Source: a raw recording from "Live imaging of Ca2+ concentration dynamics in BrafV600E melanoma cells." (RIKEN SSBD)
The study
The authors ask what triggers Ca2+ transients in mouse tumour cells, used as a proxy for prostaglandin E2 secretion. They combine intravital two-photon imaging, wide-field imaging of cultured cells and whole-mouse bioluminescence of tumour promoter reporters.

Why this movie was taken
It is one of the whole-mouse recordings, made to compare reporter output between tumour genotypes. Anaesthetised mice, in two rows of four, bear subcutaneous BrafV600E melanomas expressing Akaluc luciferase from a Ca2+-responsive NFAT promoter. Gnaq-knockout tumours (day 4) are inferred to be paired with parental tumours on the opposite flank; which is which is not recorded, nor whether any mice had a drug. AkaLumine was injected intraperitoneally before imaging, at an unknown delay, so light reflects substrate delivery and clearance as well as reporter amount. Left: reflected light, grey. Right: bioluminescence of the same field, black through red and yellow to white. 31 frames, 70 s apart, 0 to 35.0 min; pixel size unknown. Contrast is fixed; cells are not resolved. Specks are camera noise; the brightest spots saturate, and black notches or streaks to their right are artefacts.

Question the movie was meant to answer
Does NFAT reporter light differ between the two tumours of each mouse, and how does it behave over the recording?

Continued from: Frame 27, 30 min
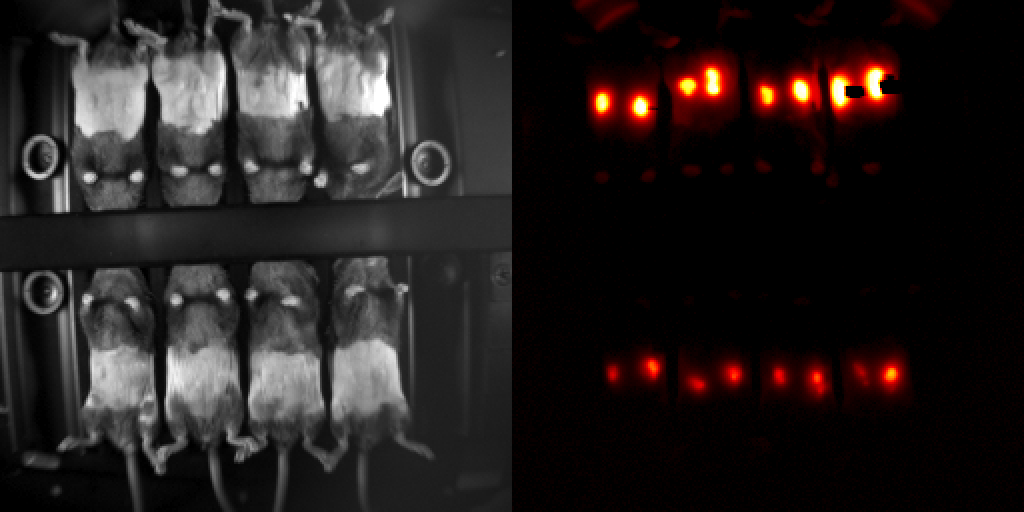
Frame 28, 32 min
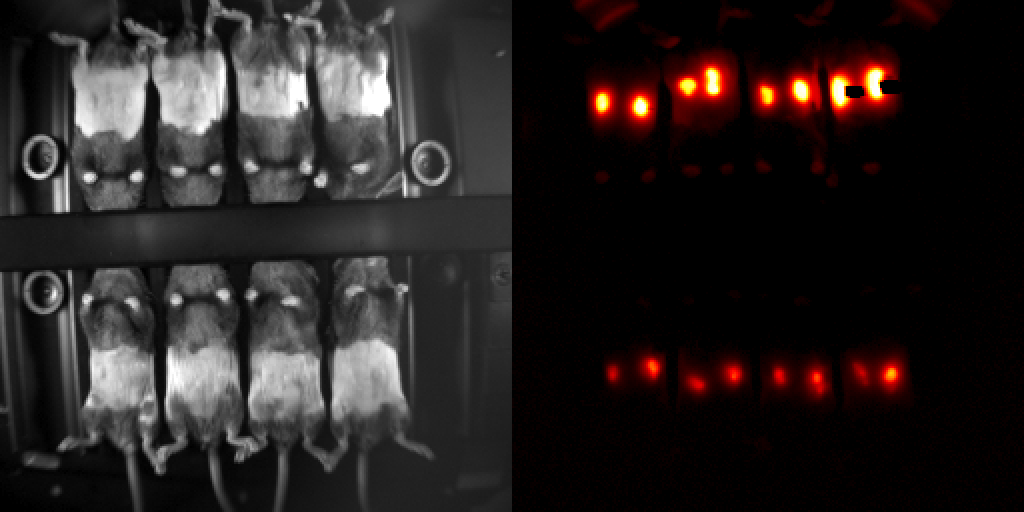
Akaluc output in the first upper-row mouse has slipped a little further. The short readout streak still beside one of its tumours at 30 min is no more than a trace at 32 min, extending the shortening seen since 16 min, and the other tumour, whose core is now below saturation, loses about 3%. This supports reading the 30 min change as part of a slow decline, and AkaLumine clearance remains the simplest explanation. The loss is shared by both flanks, as a fall in circulating substrate would predict, but the tumour that faded first is now readably the dimmer of the pair.

The fourth mouse's artefacts persist, and the second and third mice hold within a few per cent. The four brighter lower-row tumours lose another 2 to 4%, a slower fall than before. The weaker tumour of the last lower-row mouse brightens by about 40%, another of its isolated swings. Ears, heads and trunks stay in place, so gross posture is not the cause of the shared decline. Every readable left-right ranking stands, which fits a stable reporter pool but still cannot be assigned to Gnaq loss.

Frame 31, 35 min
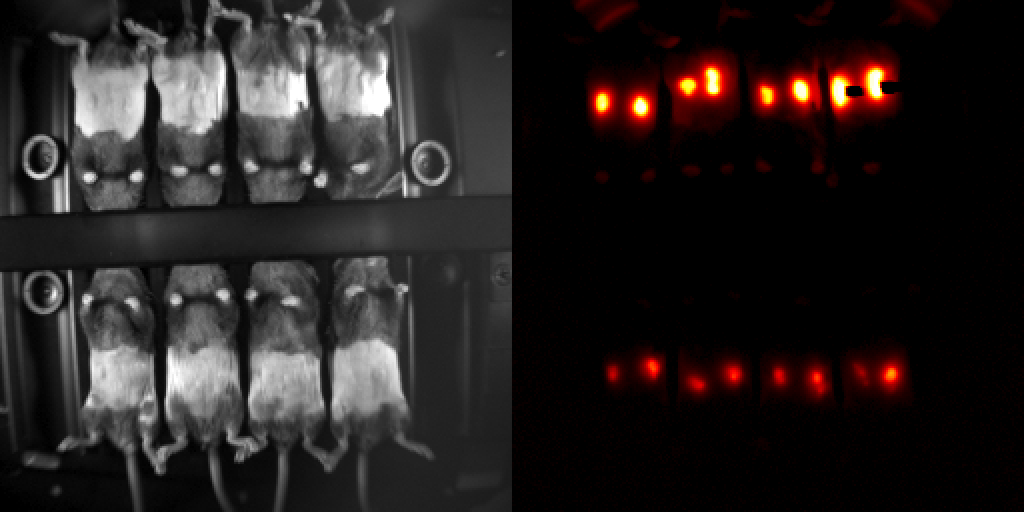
AkaLumine supply is probably still falling as the recording ends, with no abrupt shared change in Akaluc turnover. From 32 to 35 min the four brighter lower-row tumours lose about another 10 to 13%, and the weaker partners of the first three some 8 to 12%. In the last mouse the weaker tumour drops by about half between 33 and 34 min and then partly recovers, an isolated swing more like movement of overlying tissue than substrate loss. In the upper row, both tumours of the first mouse dim, one now clearly below the other, and the second mouse's weaker tumour loses about 9%. The fourth mouse's artefacts are thinner, and the tumour with the larger bright area at the start now has the smaller one.

Every ranking readable at the start has lasted all 35 min, but the size of the asymmetry has changed with substrate supply. Different reporter pools, perhaps from different past Ca2+–NFAT activity, could produce the lasting difference, but so could tumour size, perfusion or depth. Without the genotype of each flank, a Gnaq effect cannot be concluded.

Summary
Ca2+ signalling activates calcineurin and NFAT, which drives Akaluc expression, and Akaluc then oxidises AkaLumine to make light. The signal therefore combines accumulated reporter with current substrate, oxygen and ATP supply. Nearly every tumour brightened at first, probably as AkaLumine arrived. The weaker tumours of the second and third upper-row mice rose about 4-fold and 6.6-fold and peaked at about 17 and 23 min, then fell by about 28% and 14%. In the first upper-row mouse the readable rims peaked at 6 to 8 min and fell by about half. Its saturation artefacts were gone beside one tumour by 16 min and beside the other by about 32 min; the second mouse's had gone by about 30 min. The fourth mouse's cores stayed saturated, but their rims fell by about 35% and 15% from their peaks.

The lower row declined most. Its brighter tumours peaked between 2 and 8 min and then lost 60 to 85% of their light, with half-times of about 12 to 18 min from 16 min onward. The weaker partners of the first and third mice lost more than half, that of the second about 30%, and that of the last fluctuated. Rankings readable at the start never reversed. Such smooth, shared changes fit substrate kinetics better than new NFAT transcription, though neither was measured separately.

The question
The movie answers this partly. Two flanks differ throughout in six of eight mice: the second and third upper-row mice and all four lower-row mice. In the first upper-row mouse both tumours are saturated early, but one is readably dimmer from about 24 min, having faded faster. The fourth cannot be ranked by peak brightness. In both of these mice the tumour with the larger bright area at the start had the smaller one at the end, so a ranking read at one time may not hold. Light rises, plateaus or declines depending on the tumour, so the size of the difference depends on when it is measured. If the flanks carry paired genotypes, the difference could reflect Gnaq-dependent NFAT activity, but the movie does not say which tumour is knockout. BRAFV600E itself raises NFAT activity through MEK/ERK in human melanoma cells (PMC2768445), so some reporter light may be independent of Gnaq. Tumour size, viable cell number, perfusion and depth also remain possible causes, so a Gnaq effect is not shown.

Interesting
1. The contrast between flanks changes. It narrows in most mice: the bright-to-weak ratio of the foci falls from about 7 to 3 and from 7 to 2 in the first two lower-row mice. It barely changes in the third after 8 min, and widens in the first upper-row mouse. Slower perfusion of some tumours could explain this; in other work, young subcutaneous tumours peaked later after D-luciferin, which was attributed to immature vessels (PMC2910476). I am confident of the change, unsure of the cause. Unsaturated time courses with a perfusion tracer and a constitutive luciferase would test it.

2. The upper-row mice are brighter, and most of their tumours peak later and fall more slowly than those of the lower row. Injection timing, tumour burden or an unrecorded treatment could separate the rows. The lower-row fall is faster than the roughly 40 min serum half-life of AkaLumine reported elsewhere (PMC4911627), so clearance may differ or another limit may add to it. Timed injections with randomised positions would help, as would tumour weights and Akaluc protein assays.

3. Some tumours have two lobes. In the third upper-row mouse's weaker tumour, the headward part started at about a fifth of the tailward part's brightness, matched it by about 16 to 21 min and then exceeded it, so its delay is real. Separate cell clusters or uneven perfusion could produce this. Histology for Akaluc, nuclear NFAT and vessels, together with intravital Ca2+ imaging, could distinguish these possibilities.

